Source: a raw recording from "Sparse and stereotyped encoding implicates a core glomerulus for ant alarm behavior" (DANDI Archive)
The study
The authors image odour-evoked calcium signals in the antennal lobe, the brain's first smell centre, of living clonal raider ants (Ooceraea biroi). They ask how alarm pheromones are represented across its glomeruli, and how alike this is between individuals.

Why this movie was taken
It is one of many recordings, each with one odour (alarm pheromone, general odorant or paraffin oil control), and belongs to the unilateral alarm pheromone set. An adult worker, 98-104 days old, expresses GCaMP6s in olfactory sensory neurons (ObirOrco-QF2, 15xQUAS-GCaMP6s; also ie1-DsRed); their axons brighten as calcium rises. 12% 6-methyl-5-hepten-2-one is given from 2.3 to 7.3 s. Two-photon volumes of the right lobe, 0.83 per second, 40 frames, 0 to 47.18 s; 0.385 µm per pixel; up lateral, right anterior, though the picture may be rotated or mirrored. Left: fluorescence, maximum projection of 8 of 33 planes (35-140 µm deep, 15 µm apart), dim planes brightened. Right: largest dF/F among those planes against the first two volumes, black 0% or less, white +150%; falls are not shown. Depth is lost and tissue between planes omitted. Sideways shifts were cancelled, but remaining movement, depth drift and bleaching were not; motion can cause speckle, patches or bright edges at right. No glomeruli are labelled.

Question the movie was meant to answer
Does fluorescence in the antennal lobe change around this odour, and if so where, when and for how long?

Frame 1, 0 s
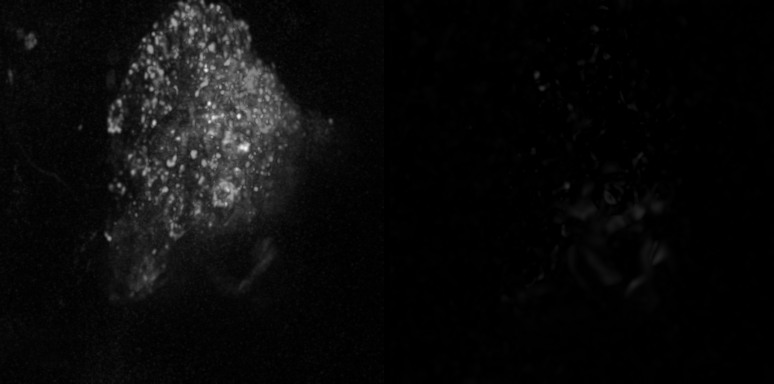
The antennal lobe is waiting, unstimulated, for the odour. Olfactory sensory neurons have their cell bodies in the antenna and send axons through the antennal nerve into this lobe. In insects generally, axons carrying the same odorant receptor, paired with the co-receptor Orco, converge on a glomerulus; clonal raider ants have about 500 glomeruli. Odour binding opens receptor channels, the neurons spike, and calcium enters their terminals, where it drives transmitter release onto projection neurons and local neurons. GCaMP6s reports that presynaptic calcium, so this is the lobe's input rather than its output. The ketone about to be delivered will show which receptor types respond, and whether they form a few glomeruli or many.

The labelled lobe glows at rest, its diffuse neuropil studded with bright grains and a few ring-like profiles. Individual glomeruli are hard to outline because depths are superimposed. The grains might be axon swellings or autofluorescent deposits in this old worker; brightness alone does not indicate activity. The dF/F panel is almost black, with only faint patches toward the medial end. This volume helps define the baseline, so near-zero change is expected, and those patches probably reflect slight movement or resting fluctuation.

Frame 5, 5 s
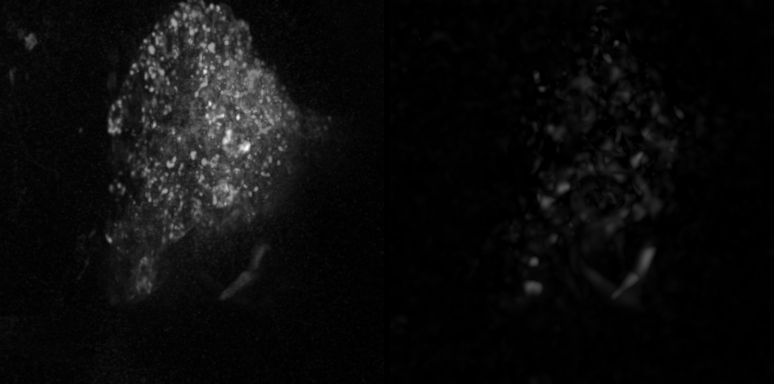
About 2.5 s into the ketone delivery, the lobe shows no clear receptor-specific response yet. The volume 1.3 s after onset was still nearly dark in dF/F. Now weak rises are scattered through the neuropil, with a few compact spots near the posterior edge and two at the medial-posterior tip. Some may be glomeruli where calcium is entering sensory terminals, but the evidence favours brain movement for much of this. The grains beside the brightest central one and the profile at the tip have changed appearance, as if the tissue had shifted in depth. The tip spots had already appeared around odour onset and then faded, so they do not follow the stimulus steadily.

The slender strand medial to the lobe was changing shape before the odour, so its strong signal is probably displacement rather than neural activity. A genuine odour response should persist in the same glomeruli over the next volumes.

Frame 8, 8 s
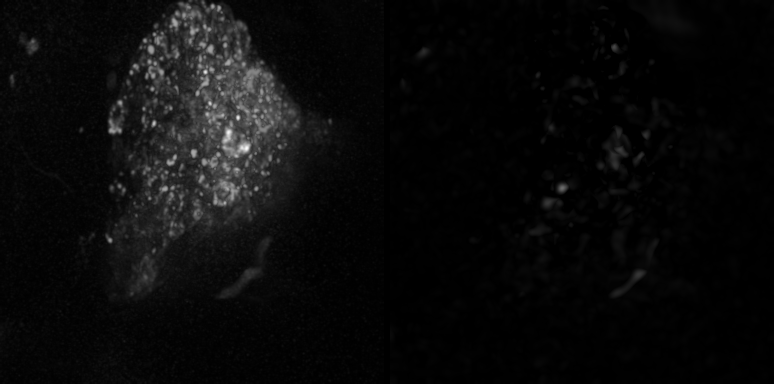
One glomerulus probably begins to load with calcium now. It is a rounded profile about 11 µm across, and the brightest central grain is its anterior part. Its mean rise was only 1 to 2% at 6 to 7 s and reaches about 10% at 8 s, while the surrounding neuropil stays near 2%. At 5 s this profile also gained about 8%, but its surroundings rose with it and both fell back. Now it rises alone, which favours calcium entering the terminals of one receptor type over a depth shift, although one volume is thin evidence. The lag behind the valve is not surprising: in comparable recordings of this species, the first five volumes served as baseline because responses were typically not yet detected (PMC11265976).

Two smaller adjacent patches in the posterior-medial neuropil are a second candidate. They stay raised from 5 to 8 s; the stronger, about 4 µm wide, holds near 50% at 6 to 7 s and drops to about 30% just after the ketone stops. The scattered rises of 5 s had mostly gone by 6 s while odour was still flowing, so they were probably movement, as are the flickering tip spots and medial strand.

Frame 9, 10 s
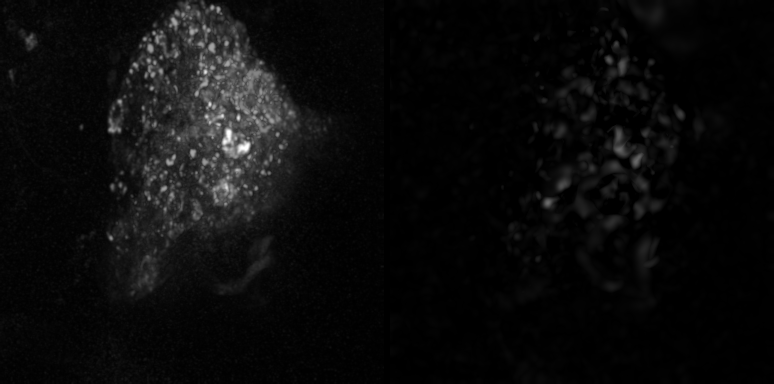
The central glomerulus goes on loading with calcium just as the brain shifts within the head. Its mean rise doubles to about 19%, and its lateral and medial arms now light up with the bright grain. The rest of the lobe averages about 5%, no more than at 5 s, when a shift of similar size lifted this profile by only 8%; movement alone therefore does not account for it. A receptor type responding to the ketone is the likelier cause. In another recording of this ant given the same ketone, the matching profile brightens over the same seconds and stands far above the lobe; with 4-methyl-3-heptanone it does not stand out.

Elsewhere movement dominates. Weak rises across the lobe are often crescents or partial rings, notably around the ring-like profile medial to the central glomerulus, and the medial strand has changed its outline. Muscle contraction or haemolymph pumping could move the brain, but the frames cannot show the cause.

The two posterior-medial patches remain raised. The formerly stronger one is smeared and dimmer while its neighbour is brighter and more compact, so calcium clearance and displacement cannot be separated there.

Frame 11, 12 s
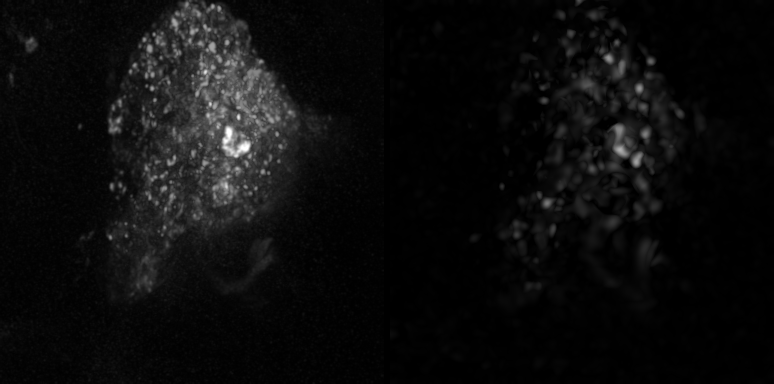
The central glomerulus keeps filling with calcium after the ketone has stopped. Its mean rise climbs from about 19% to 39% between 10 and 12 s, roughly four times that of the neuropil around it, and its arms join the bright anterior grain into a hook. The rise grows volume by volume while its neighbours flicker, as slow presynaptic loading would produce. In comparable recordings of this species the response peak is measured from the ninth to the fourteenth volume (PMC11265976), so a rise at this time fits an odour response. Part of its amplitude probably comes from the depth shift that also lifts the surroundings.

The brain is still moving back and forth. The crescents around the ring-like profile largely vanish at 11 s and partly return at 12 s, while the medial strand changes outline in the same volumes, so both probably follow one mechanical cycle such as pumping or muscle activity.

Of the two posterior-medial patches, the formerly stronger one has fallen to about 15%, as calcium clearing from terminals or tissue leaving the plane would do. Its compact neighbour persists.

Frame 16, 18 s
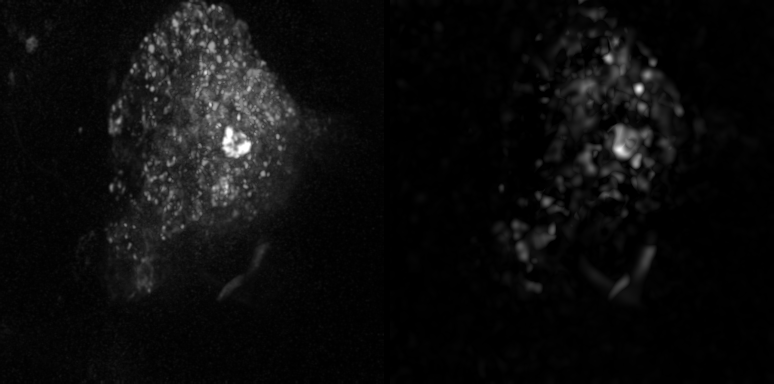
The central glomerulus holds a strong, slowly growing calcium signal 10.7 s after the ketone ended. Its mean rise goes from about 39% at 12 s to 56 to 59% at 17 to 18 s, against about 10% around it, and the hook spreads over most of the rounded profile. Axons that are still firing, ketone lingering at the antenna or slow calcium clearance could each prolong it. In flies, some sensory axon calcium responses also outlast the odour (PMC5960692).

The rest of the lobe looks different. A compact grain anterior-lateral to the glomerulus climbs from 12 s and stays high, but it is only about 3 µm wide and may be sliding into focus as the tissue drifts in depth. A softer patch of lateral neuropil, strongest at 15 to 17 s and weaker at 18 s, is broad enough to be a glomerulus but follows no clear time course.

At 18 s the posterior-medial neuropil and the neuropil medial to the central glomerulus brighten just as the strand gains a new outline, so another movement probably explains both. Of the posterior-medial pair, the first patch is near baseline and only its neighbour stays raised.

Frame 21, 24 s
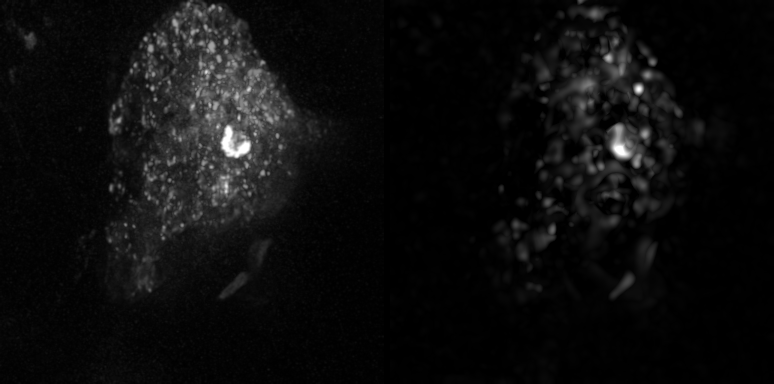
The central glomerulus keeps its calcium signal about 17 s after the ketone ended, while the tissue around it moves in a mechanical cycle. Its mean rise stays between about 56 and 68% from 19 to 24 s, five to six times that of the surrounding neuropil. Small dips at 21 and 23 s and gains at 22 and 24 s are shared with the compact anterior-lateral grain, so depth shifts probably modulate the apparent amplitude on top of a sustained presynaptic signal.

Rings of signal around the ring-like profile medial to the glomerulus appear at 21 s, vanish by 23 s and return at 24 s, while the medial strand repeatedly changes which segments are visible. Axons would not gain and lose calcium as alternating rings, so tissue is probably moving through the sparse planes as the brain is pumped or pulled.

The lateral neuropil patch also fluctuates, stronger at 19 and 22 s and weaker between, which weakens its reading as a glomerular response. The compact posterior-medial patch persists with little decay, fitting a depth offset better than calcium clearing from terminals.

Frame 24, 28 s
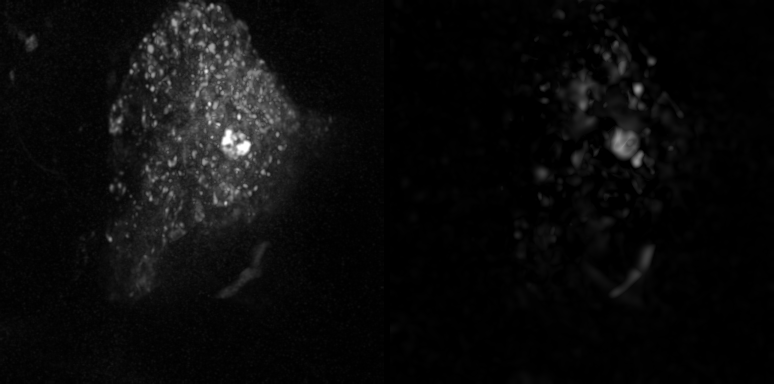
The brain has probably swung back toward the depth it held before the odour, and the central glomerulus stays bright through the swing. The widespread rises change little from 24 to 27 s, then halve within one volume at 28 s, about 20 s after the ketone ended, while different grains come into view in the medial neuropil. Terminals of many receptor types would be unlikely to clear calcium in step with such a change in structure, so most of that widespread signal was displacement.

The glomerulus behaves differently. Its mean rise drops from about 67% to 44% and its hook breaks into several lobes, so some of the earlier amplitude came from depth. Yet the neuropil around it is back near 5%, the level it had at 5 s, when the glomerulus gained only 8%. A lasting calcium rise in these terminals explains the remainder best.

The compact posterior-medial patch goes from raised to almost gone over the same volume, so lingering presynaptic calcium looks unlikely there. The compact anterior-lateral grain and the soft lateral patch keep weaker signals, which incomplete return could explain.

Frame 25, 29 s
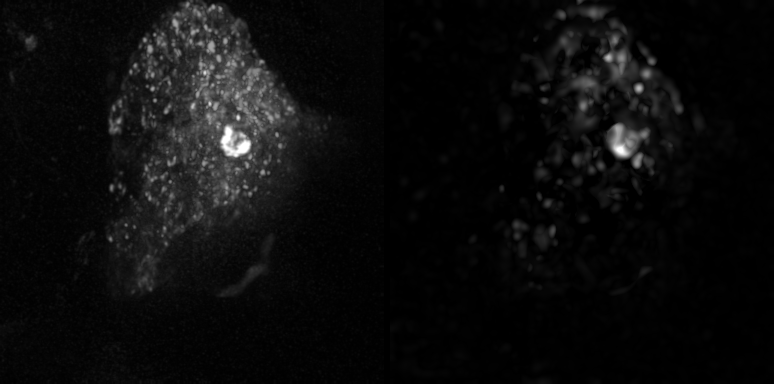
The brain has moved again within one volume, and the central glomerulus keeps its calcium signal about 22 s after the ketone ended. Its lobes close into a thick hook and its mean rise goes from about 44% back to 67%, most strongly along its medial arm. Fresh odour-driven calcium entry is not needed for this jump: the surrounding neuropil gains in the same volume, so the tissue probably slid back to the depth where more of the glomerulus is sampled.

At the same time the medial strand thins and loses nearly all its apparent rise. The strand nears baseline while the neuropil departs further from it, so the tissue is probably tilting or deforming rather than moving as one block.

Weak rises also return across the lateral neuropil and as a narrow band along the anterior-lateral margin, where a shifted edge would produce one, and faint spots reappear posterior-medially. Small activity beneath this movement cannot be excluded, but nothing there follows the odour as the central glomerulus does.

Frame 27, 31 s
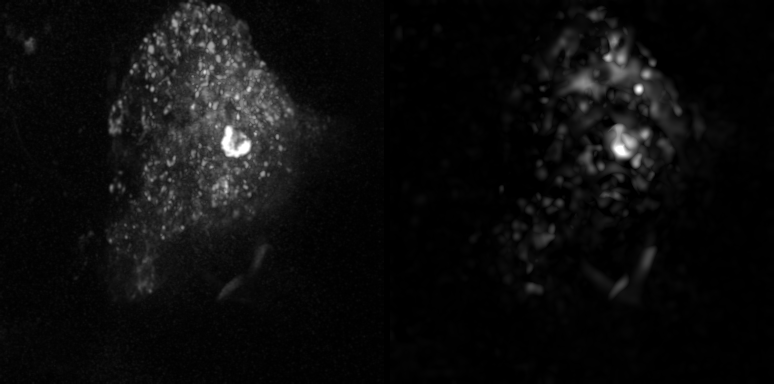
The central glomerulus remains loaded with calcium about 24 s after the ketone ended, and movement still modulates what is seen. Its mean rise is about 67% at 30 s and 77% at 31 s, when the surrounding neuropil also reaches one of its highest levels, so the extra gain is probably shared displacement on top of a steady presynaptic signal.

The medial strand regains its apparent rise and a faint second limb, and by 31 s it has separated into two segments, as a thin structure would when it slides across the sparse planes. The arcs around the ring-like profile also strengthen, and a cluster of grains comes into view there.

The lateral neuropil changes little at 30 s, then brightens at 31 s into a broad, soft patch. Spontaneous calcium entry in sensory terminals could do this, but the patch has waxed and waned repeatedly and returns alongside fresh grain changes, so deforming tissue remains likelier. The compact anterior-lateral grain stays high throughout, consistent with a residual depth offset.

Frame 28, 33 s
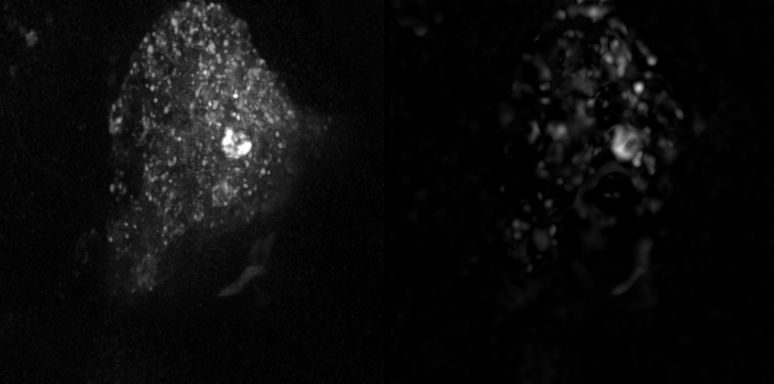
The brain has shifted again, and the central glomerulus follows it only in part. Its hook breaks into several lobes, much as at 28 s, and its mean rise falls from about 77% to 54%, while the surrounding neuropil drops by more than a third and a small bright grain comes into view lateral to it. The lobe may be passing through a similar depth a second time, which would fit a repeating pull or pump on the brain. Even so, the glomerulus keeps a strong calcium signal about 25 s after the ketone ended.

The soft lateral neuropil patch collapses into faint speckle over this interval. GCaMP6s could decay this fast, but a loss that coincides with the reshaping favours displacement, weakening the case for spontaneous calcium entry there. A thin arc now borders the dark area medial to the glomerulus, and the medial strand rejoins and changes outline, so the deformation extends beyond the labelled neuropil.

A rounded patch and a sliver at the lobe's edge appear posteriorly. In one volume they could equally be displaced tissue.

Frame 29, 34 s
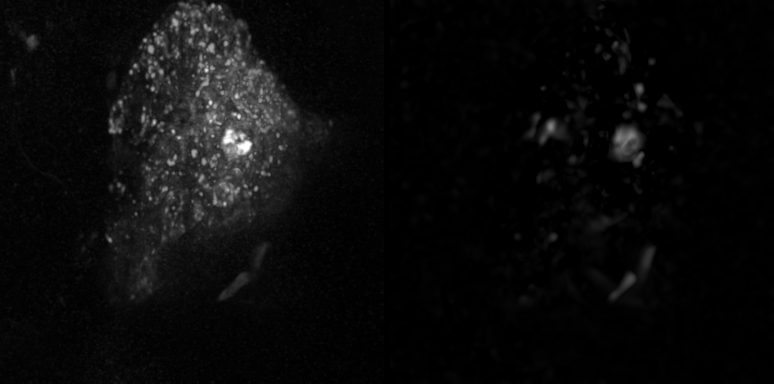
The brain has swung almost back to its pre-odour depth, and the central glomerulus alone stands clearly above its surroundings. The neuropil around it falls to about 3%, as low as at 6 to 7 s, and its grains resemble those of 6 s closely. The glomerulus nevertheless keeps a mean rise of about 36%, where at 6 s it showed 2%. A depth offset should have vanished with the rest, so this remainder is the best evidence yet for calcium held in the terminals of one receptor type, about 27 s after the ketone ended. Its fall from 54% within one volume suggests that movement had inflated the larger values.

Elsewhere the scattered rises fade, including those at the lateral tip and posterior-medially, and the arc bordering the dark medial area disappears. A faint thin fibre appears posterior to the lobe and the medial strand splits into two segments. Displacement explains this loss better than many terminals clearing together.

The small posterior patch survives a second volume but changes from rounded to forked. That reshaping suggests sliding tissue, though weak local activity cannot be excluded.

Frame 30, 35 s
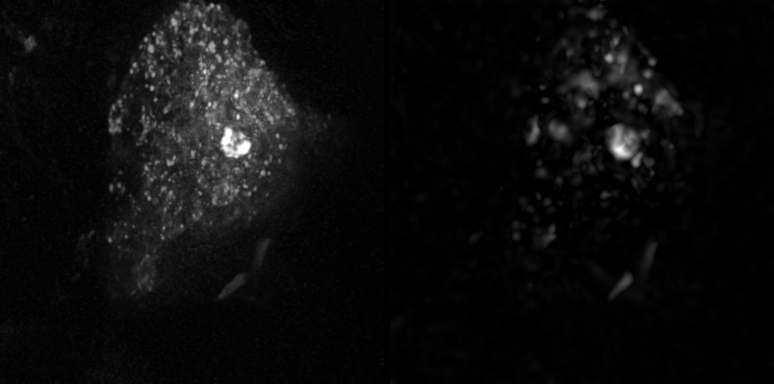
The brain has swung away from its pre-odour depth again, and the central glomerulus's apparent calcium rise strengthens with it, from about 36% to 66%. Its separate lobes close into a thick hook while the surrounding neuropil gains, and soft patches return in the lateral neuropil and along the anterior-lateral margin. The same combination followed the lobed state at 28 s, so a recurring pull or pump on the brain explains the added amplitude. Beneath it, the sustained presynaptic signal revealed at 34 s is probably still present about 28 s after the ketone ended.

The soft patches are broad enough to be glomeruli, so spontaneous presynaptic calcium cannot be excluded, but they reappear in step with the movement. The posterior patch goes from forked back to rounded, with a separate sliver at the lobe's edge, again suggesting sliding tissue. The medial strand barely changes this time, so the deformation is uneven across the tissue.

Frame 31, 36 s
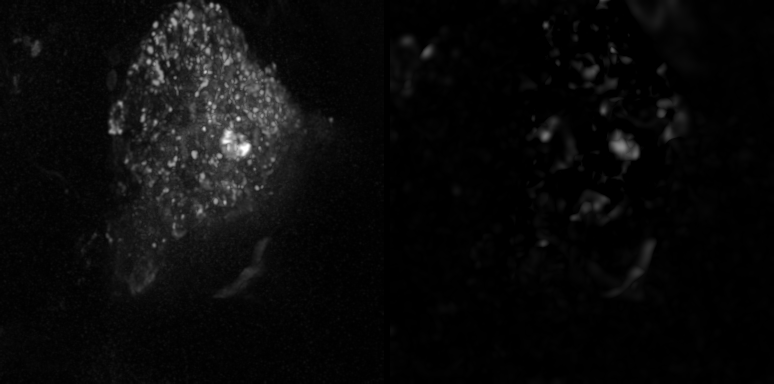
The brain has probably made a larger shift, and the central glomerulus's calcium signal shrinks without disappearing. Its hook breaks into dimmer lobes and its mean rise falls from about 66% to 29%, the lowest since 11 s, yet the neuropil around it is only about 3%. The terminals therefore still seem loaded about 29 s after the ketone ended, with less of the glomerulus in the sampled planes.

This depth is not simply the starting one. The grains around the glomerulus resemble the first volumes less than at 34 s, and new arcs appear posterior and medial to it and along the anterior margin. Rises also appear beyond the lobe, in structures posterior-lateral to it and as a faint haze anterior-laterally, where sensory terminals are not expected, so the surrounding tissue seems to move too.

The soft lateral patches fade, and the compact anterior-lateral grain, raised through most of the recording, loses its rise within one volume. Tissue leaving the planes fits that better than slow calcium finally clearing. The medial arcs are broad enough to include a glomerulus, but one volume cannot show activity there.

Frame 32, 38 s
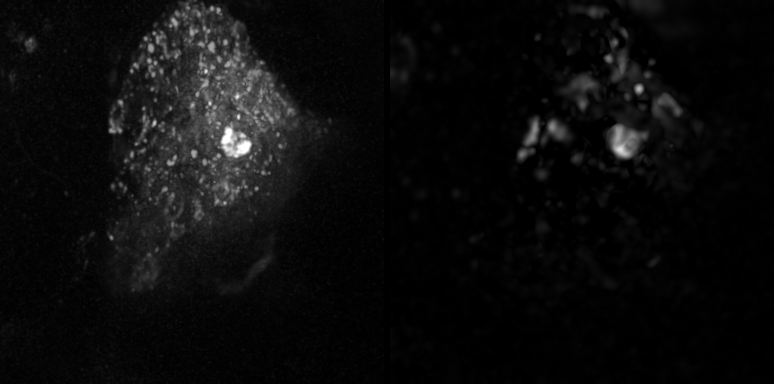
The brain has swung again, and the central glomerulus regains a strong calcium signal about 30 s after the ketone ended. Its mean rise returns from about 29% to 60% as it fills into a lobed mass, although the surroundings resemble the starting volumes more closely than a moment ago. A simple depth offset would predict the opposite, so lasting calcium in these terminals remains the better reading, with movement changing how much of the glomerulus is sampled.

The compact grain anterior-lateral to it is bright again after vanishing at 36 s, which supports tissue leaving and re-entering the planes there. The medial arcs at 36 s have gone, so they probably were not sustained presynaptic activity.

The medial strand has thinned and lost nearly all its rise, while soft lateral patches return and elongated rises appear along the posterior margin. Lateral gain with medial loss suggests the lobe is tilting or deforming. The lateral patches could include spontaneous terminal activity, but they again return together with a movement.

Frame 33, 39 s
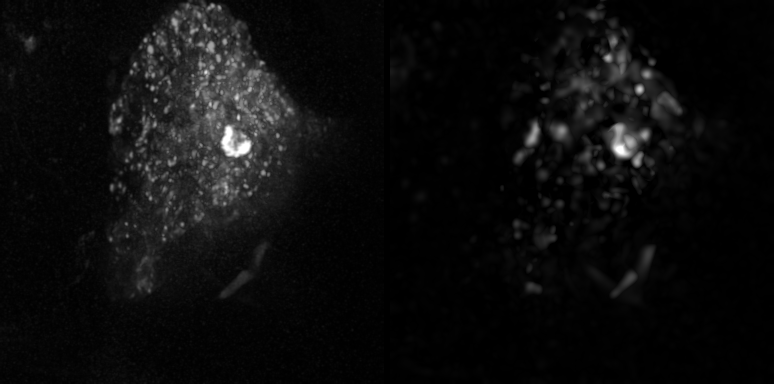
The central glomerulus holds its calcium signal about 31 s after the ketone ended while the brain shifts around it. Its mean rise goes from about 60% to 71% as it closes into a thick hook, and two small bright bodies appear along its anterior and medial flanks. These bodies vanish and return between volumes while the glomerulus stays bright, so they are probably separate structures sliding through the planes. Fine speckle spreads through the medial neuropil while grains there change appearance, as the same movement would produce.

The medial strand regains its rise as two straight segments with a faint second limb, so the lateral-gain, medial-loss tilt I suggested at 38 s does not describe this movement: both sides now gain.

The elongated rises along the posterior margin, the rounder patch just inside them and the anterior-lateral band stay largely in place. In another recording of this ant, with 4-methyl-3-heptanone, rises at the matching posterior sites accompany widespread movement, so a depth offset is likelier than a response to this ketone.

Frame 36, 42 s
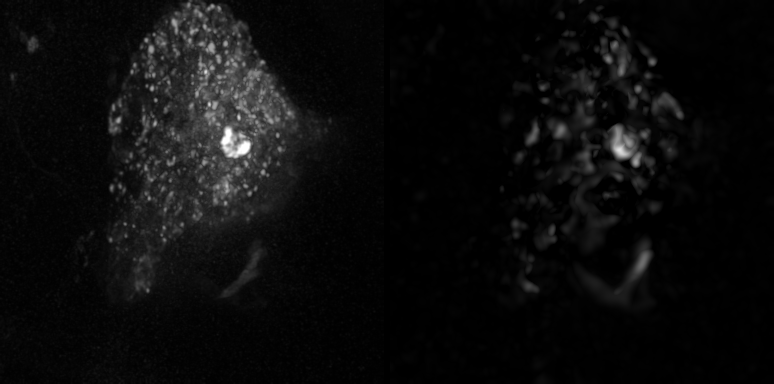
The central glomerulus stays loaded with calcium about 35 s after the ketone ended, through a fairly still interval. From 39 to 41 s it keeps its hook and a mean rise of 67 to 71%, showing no sign of clearing. At 42 s it dips to about 59%, but the surrounding neuropil dips too as the medial side of the lobe deforms, so displacement probably causes the dip.

Over the quiet volumes the medial strand went from two segments to a thinner, curved profile. It can therefore move largely independently of the lobe and is a poor guide to the neuropil's depth.

At 42 s a broad curved rise, faintly begun at 41 s, wraps around a dark area medial to the glomerulus and continues toward the strand. Spontaneous presynaptic calcium could contribute, but a band crossing the lobe's dim medial border, with the strand thickening again, fits displaced tissue better. The posterior-margin rises and the rounder patch persist but dim slightly in the same volume, favouring a shared depth offset there.

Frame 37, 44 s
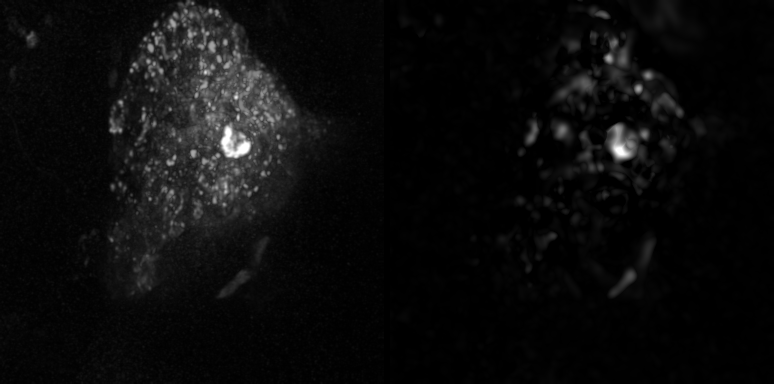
The brain has shifted again within one volume, and the central glomerulus keeps its calcium signal about 36 s after the ketone ended. Its mean rise climbs from about 59% to 67% although the neuropil around it falls to about 7%, so its signal does not simply track the movement of its surroundings. The terminals of this receptor type probably remain loaded.

The broad curved rise around the dark medial area has almost gone, leaving only thin arcs. The medial strand has dimmed and split into two offset segments, and the small bright body on the glomerulus's anterior-medial flank has nearly disappeared. This joint loss supports displaced tissue over spontaneous calcium entry along that band. Faint haze beyond the lobe anterior-laterally, outside the terminals, again suggests that surrounding tissue is moving too.

The rounder patch inside the posterior margin and the anterior-lateral band hold their places while the medial rises collapse, and a soft patch returns in the neuropil posterior-lateral to the glomerulus. Local presynaptic calcium is possible there, but nothing ties it to the odour.

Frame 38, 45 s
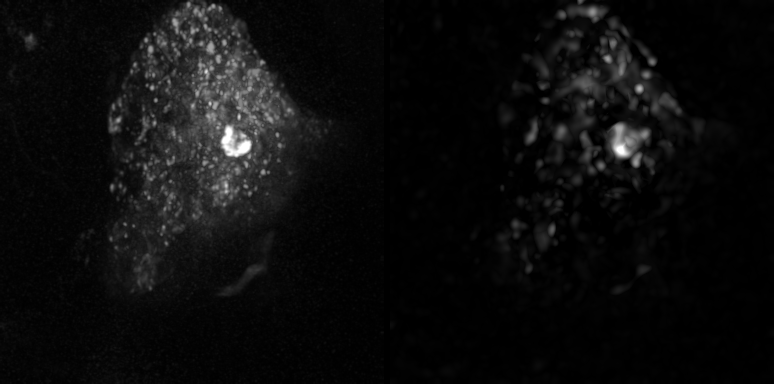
The central glomerulus is unchanged in the midst of another brain shift, with its calcium signal still about 69% about 37 s after the ketone ended. It keeps its hook while weak rises spread through the lateral, posterior and posterior-medial neuropil and lift the surroundings from about 7% to 10%. Its steadiness while its neighbours change supports a presynaptic signal of its own. The small body on its anterior-medial flank, nearly lost at 44 s, is back, as re-entry into a plane would explain.

Most of the new rises are small flecks and slivers that appear as the grains change appearance. Receptor-specific input should instead fill whole glomeruli, so sliding tissue is likelier. The medial strand's two segments join into one curved profile that loses nearly all its rise while the lobe gains, again showing uneven deformation.

The soft lateral patch broadens, and spontaneous presynaptic calcium could contribute there. The rounder patch inside the posterior margin dims slightly although the glomerulus does not, so the two are not tightly coupled.

